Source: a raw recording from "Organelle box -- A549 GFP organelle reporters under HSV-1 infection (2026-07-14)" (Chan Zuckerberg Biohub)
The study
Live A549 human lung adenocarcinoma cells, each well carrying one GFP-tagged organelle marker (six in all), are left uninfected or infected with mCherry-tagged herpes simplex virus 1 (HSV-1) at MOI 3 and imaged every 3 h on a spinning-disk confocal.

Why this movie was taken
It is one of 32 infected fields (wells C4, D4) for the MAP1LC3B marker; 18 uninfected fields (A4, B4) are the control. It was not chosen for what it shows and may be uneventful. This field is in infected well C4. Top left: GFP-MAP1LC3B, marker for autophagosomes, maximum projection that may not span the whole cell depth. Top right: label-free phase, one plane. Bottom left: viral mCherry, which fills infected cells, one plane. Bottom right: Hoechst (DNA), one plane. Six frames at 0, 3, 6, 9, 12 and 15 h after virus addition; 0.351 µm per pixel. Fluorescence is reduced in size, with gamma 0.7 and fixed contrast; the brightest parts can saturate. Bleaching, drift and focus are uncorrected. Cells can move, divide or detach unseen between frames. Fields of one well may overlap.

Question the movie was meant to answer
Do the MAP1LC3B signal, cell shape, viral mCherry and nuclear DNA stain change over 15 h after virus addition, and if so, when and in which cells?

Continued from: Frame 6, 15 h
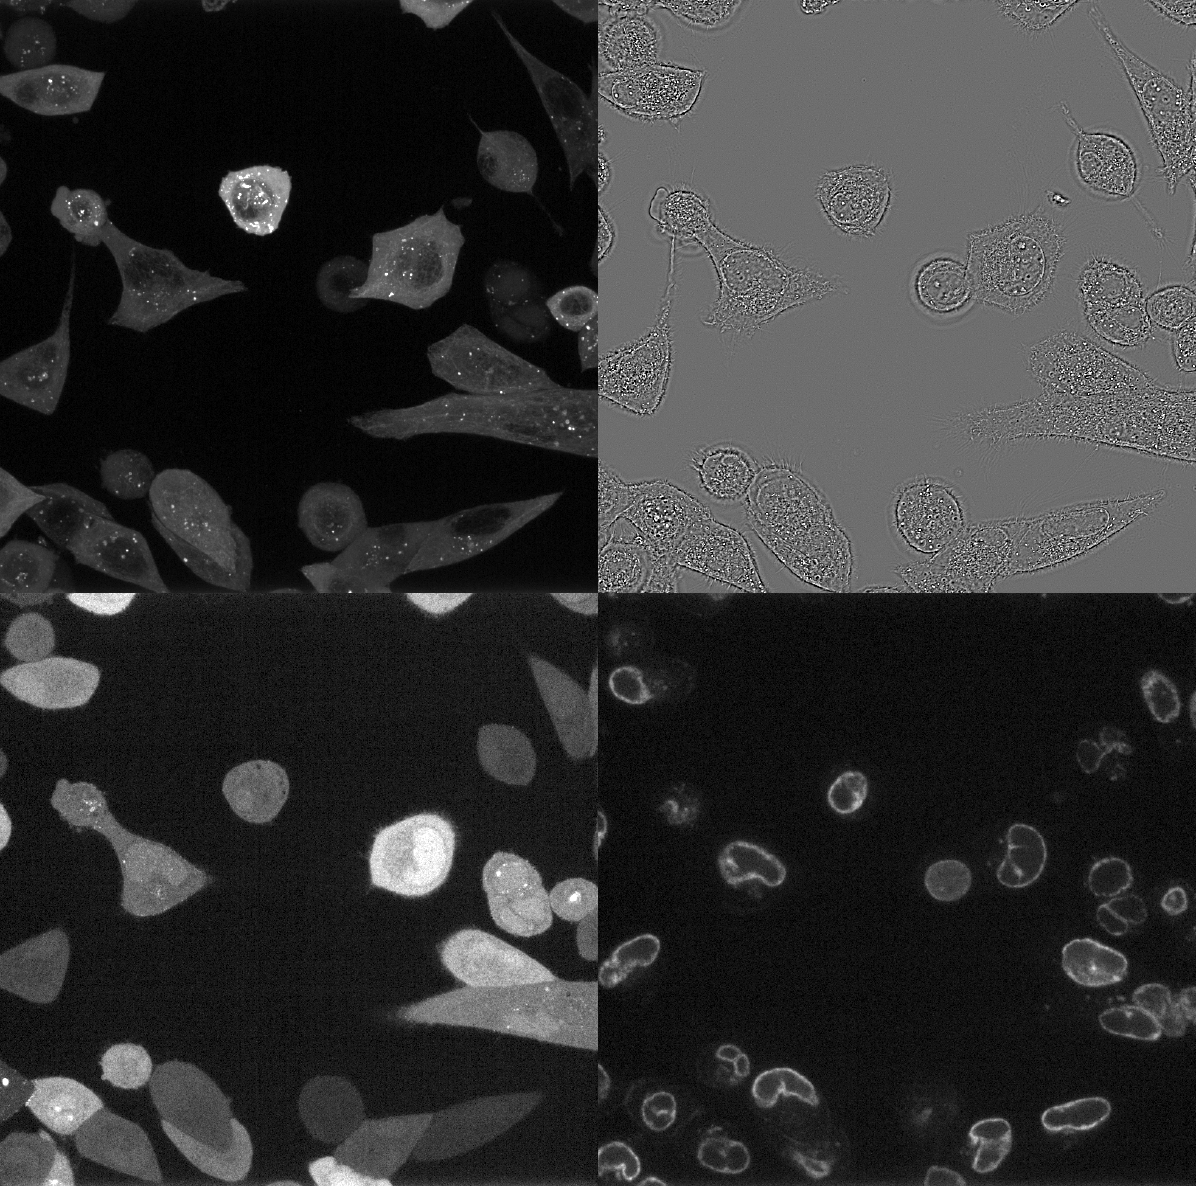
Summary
These A549 cells move from basal autophagy into late HSV-1 infection within 15 h. At 0 h they are mostly spread, with diffuse and punctate LC3, textured nuclei and no detectable mCherry. They begin to retract by 3 h and lose nearly half their spread area by 6 h, when reporter first appears, some of it in nuclear foci. At 9 h reporter fills about three quarters of the cell area and DNA lies at the rim of cleared nuclei, as expected if replication compartments displace chromatin (PMC6832731). By 15 h nearly every cell is positive, and mCherry has been concentrated in one central nucleus since 12 h. That central cell was probably the large spread cell beside the spindle-shaped one at 0-3 h. The large central cell of 0-3 h is a different cell, probably the lower-left one that stayed round until it re-spread at 15 h.

LC3 puncta peak at different times: around 9 h in the multinucleate body, at 9-12 h in the central cell and at 12 h in the upper-left cell, before falling. Early autophagosome accumulation followed by viral restraint would fit, as would changing clearance; ICP34.5 restrains autophagy in neurons and fibroblasts but not in every epithelial cell (PMC9655901). Cell shape remains dynamic, and some infected cells re-spread.

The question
Largely answered for timing, not for mechanism. Viral mCherry is first detectable at 6 h, widespread by 9-12 h and brightest at 15 h. DNA shifts from textured fill to rims and crescents, suggestively at 6 h and clearly at 9-15 h, mainly in positive cells, whereas nuclei in uninfected fields mostly stay filled; a reporter-negative round cell also keeps evenly filled DNA. Cells lose about 17% of their spread area by 3 h and 44% by 6 h, often before reporter, while cells in three uninfected fields spread further, so retraction goes with virus exposure even though it precedes mCherry. Nuclear counts stay level here but rise in two uninfected fields, where cells divide. The total LC3 puncta signal roughly doubles by 9 h and returns near its 0 h level by 15 h, while it falls in the uninfected fields; the compact cell stays bright. These differences tie the changes to the infected wells, but the uninfected fields come from separate wells and puncta alone do not measure flux.

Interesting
1. Infected cells may fuse. The right-hand pair differs several-fold in mCherry at 6 h and is nearly even at 12 h within one outline, though it is two-lobed again at 15 h; a contracted cell matches its connected neighbour at 15 h. Viral glycoproteins could drive this, but each cell's own expression or overlap could too, since the contracted cell carried a trace of reporter at 12 h. Unsure; test with membrane-labelled z-stacks, photobleaching across the neck and frequent imaging.

2. The round cell beside the central one lacks reporter through 15 h despite apparent contact with a strongly positive cell. It was the spread, spindle-shaped cell at 0-3 h, so it rounded without ever showing reporter. It may have escaped infection, blocked it early or lost viability; in fibroblasts a rare group of abortively infected cells starts antiviral signalling (PMC6570482). The lack of reporter is clear, the cause unknown; test with ICP4 staining, viral-genome FISH and a viability dye.

3. The compact cell turns positive late, and its LC3 forms a ring and clumps at 12 h, then patches at 15 h as dark, vacuole-like spots appear. Blocked clearance or LC3 lipidation on damaged single membranes could do this. The coarse structures are clear, mechanism speculative; test with tandem mCherry-free pH-sensitive LC3, bafilomycin, galectin-3 and ATG16L1 mutants that separate the two pathways.

